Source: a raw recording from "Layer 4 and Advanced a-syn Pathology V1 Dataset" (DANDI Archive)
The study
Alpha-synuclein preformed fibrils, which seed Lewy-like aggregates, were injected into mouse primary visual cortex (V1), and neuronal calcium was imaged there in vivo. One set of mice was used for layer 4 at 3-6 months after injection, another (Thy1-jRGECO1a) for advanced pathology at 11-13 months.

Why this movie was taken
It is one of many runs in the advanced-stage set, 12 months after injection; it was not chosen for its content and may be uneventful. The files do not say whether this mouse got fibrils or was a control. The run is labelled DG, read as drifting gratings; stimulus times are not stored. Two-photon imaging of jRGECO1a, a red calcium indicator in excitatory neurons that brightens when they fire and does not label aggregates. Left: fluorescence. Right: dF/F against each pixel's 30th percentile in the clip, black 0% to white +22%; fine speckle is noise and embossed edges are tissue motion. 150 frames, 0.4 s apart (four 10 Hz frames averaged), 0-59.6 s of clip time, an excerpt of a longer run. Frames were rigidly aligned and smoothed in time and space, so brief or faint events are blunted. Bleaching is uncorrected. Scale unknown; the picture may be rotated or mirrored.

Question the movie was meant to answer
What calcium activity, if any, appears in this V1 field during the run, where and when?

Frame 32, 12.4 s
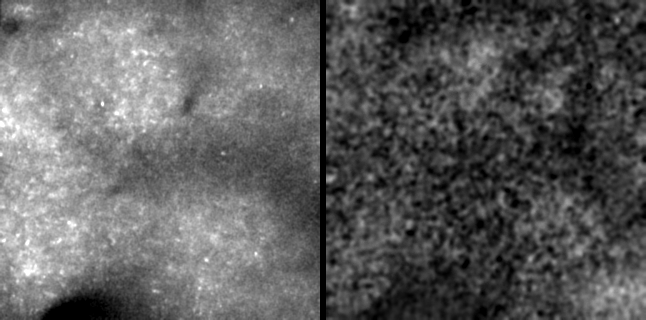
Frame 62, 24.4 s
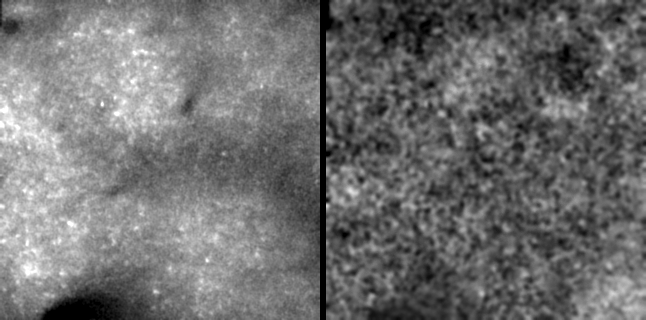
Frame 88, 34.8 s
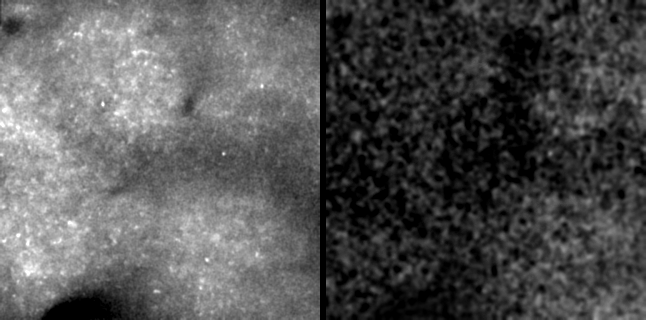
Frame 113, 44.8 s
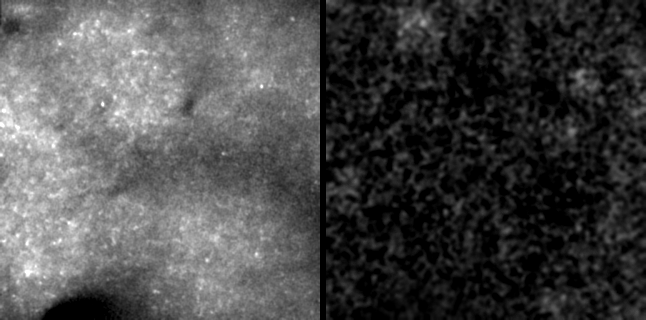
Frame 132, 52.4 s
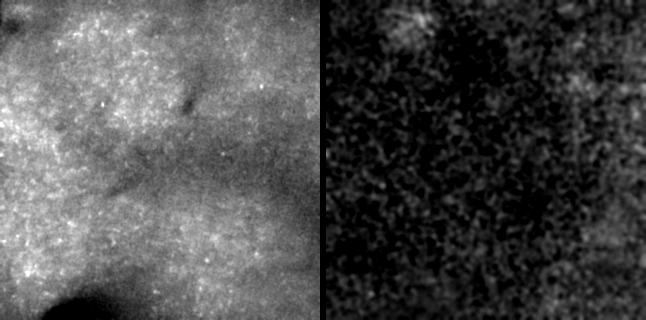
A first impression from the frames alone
Field-wide neuropil pulses repeat about every 4 s for the whole minute. Seen: the field brightens and dims together at 4.4, 8.4, 12.4, 16.4, 20.4, 24.4 and 28.4 s, then more weakly near the same beat to 56.8 s. The kymograph shows these as vertical stripes. Known: V1 neuropil can follow gratings reliably (PMC5519560, cited in the notes). Inference: a timed drive, probably the visual stimulus, fits better than random depth drift. Neuropil texture gains less than the mean, so the share that is evoked calcium and the share that is stray or out-of-focus light are unknown.

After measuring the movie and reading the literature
Visual cortex glow pulses every four seconds
In this mouse's visual cortex the whole imaged patch brightens about every 4 seconds, and the same beat appears in 4 of 5 visual-stimulation runs but not in the one no-stimulus run, so it is probably an ordinary response to gratings shown on a timer, although stimulus times are missing and stray light is not fully excluded.

Stimulus, running and pupil logs, raw 10 Hz frames and a shuttered-laser control are not available, so what follows separates a beat that is seen from a cause that is inferred.

Seen: the field in mouse 1167 pulses together every 4.0 s. Folding at 4.0 s accounts for half the detrended variance, where matched surrogates rarely exceed 17% and cycles of 3.6 or 4.4 s explain almost nothing. All 224 usable blocks share the beat, and 13 of 14 expected times hold the local peak. The first reader's list needs two corrections: 8.4 s is only a shoulder, and at least six clear pulses fall off the beat. The right edge and lower right corner respond most. Averaging and smoothing are unlikely to make the beat, since the same processing gives none in two of six movies.

The evidence for an outside timer comes from the sister movies. The beat is in 4 of 5 stimulation runs, from three mice, and not in the same mouse's single spontaneous run, although field-wide fluctuations there are larger. Put back on the run clock, the four locked runs peak 0.4 to 1.2 s into the cycle (p=0.03). The alignment is loose: the other runs' average cycle fits best at zero shift only for this movie. I infer a stimulus program of 4 s trials that starts with the recording. Random depth drift fits poorly.

What the light is made of is less certain. In this movie the pulse adds as much to dim tissue as to bright (r=-0.14), and fine texture hardly grows, as blurred or stray light would do. Against monitor light alone, the pulse weakens over a small vessel, has a strong gradient, and rises with local brightness in the three other locked runs, in full proportion only in mouse 1160. In-plane motion does not follow it. Texture match dips somewhat with pulses in every run, but removing this leaves the beat. The best account, at about 70% for this movie, is grating-evoked neuropil calcium, much of it out of focus.

That is ordinary. Mouse V1 neuropil is known to answer gratings reliably and smoothly over space (PMC5519560), and Thy1-jRGECO1a reports grating responses (PMC6181368). No paper from this dataset was found. Without injection status, nothing here speaks to synuclein pathology. The by-product is practical: the missing stimulus cycle of these runs can probably be recovered from the movies themselves.

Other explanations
Monitor light reaching the detector: about 18% as the main cause in this movie. For: clock-locked, smooth, independent of brightness here. Against: reduced over a vessel; strong right-edge gradient; proportional to brightness in mouse 1160, at most 1.5 units at its darkest; absent in one DG run.
Stimulus-locked movement in depth, running, pupil or arousal: about 8%. For: texture match falls with pulses in all six runs (r -0.23 to -0.62), and in 1167 DG and 1160 has 14-15% of its variance on the cycle. Against: removing it leaves the fold at 0.49 of 0.50 here, 0.34 of 0.45 and 0.27 of 0.30 in those two. Running and pupil untested.
Blood-volume change on the stimulus cycle: about 3%. Inference: it is normally slower and darkens fluorescence; these pulses rise and fall within about 1 s.
Free-running rhythm or random depth drift: under 5%. Against: absence in the spontaneous run and run-clock clustering.
Chance or processing artefact: under 1%.

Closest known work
Nearest: PMC5519560 (opened, passages): mouse V1 neuropil responds to gratings more strongly and reliably than somata, and is locally uniform, changing slowly across cortex. Same: grating-linked, smooth, reliable neuropil signal. Differs: OGB and GCaMP6s, known stimulus times, no fibrils.
PMC6181368 (opened, passages): Thy1-jRGECO1a V1 cells follow drifting gratings, half-decay about 110-180 ms. Same: indicator, mouse type, area, stimulus. Differs: somata with neuropil subtracted.
PMC8643497 (opened, passages): striatal fibril seeding raises spontaneous and whisking-linked activity in somatosensory cortex. Same: fibril model, two-photon. Differs: area, stimulus; neuropil used only as a correction.
Left as new: nothing biological; only that these runs' unlogged 4 s cycle can be read from the movies.

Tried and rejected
Vessel lumen as direct stray-light probe: clipped at the display floor, so only rims and a small vessel were usable.
Brightness scaling as proof of calcium here: came out against it in this movie.
Exact common phase across runs: only approximate.
Best free periods differ slightly (4.03, 3.99, 3.94, 3.97 s), within what one minute resolves (inference). 1160 also has an 8 s component.
Rise and decay kinetics: not testable at 0.4 s with 1-2-1 smoothing.
Half-cycle component: 2 s consistency 0.82 here, 0.49 in 1167 DG, 0.06 in 1160; offset response or harmonic, not resolved.
A first motion script failed on a library argument and was redone.

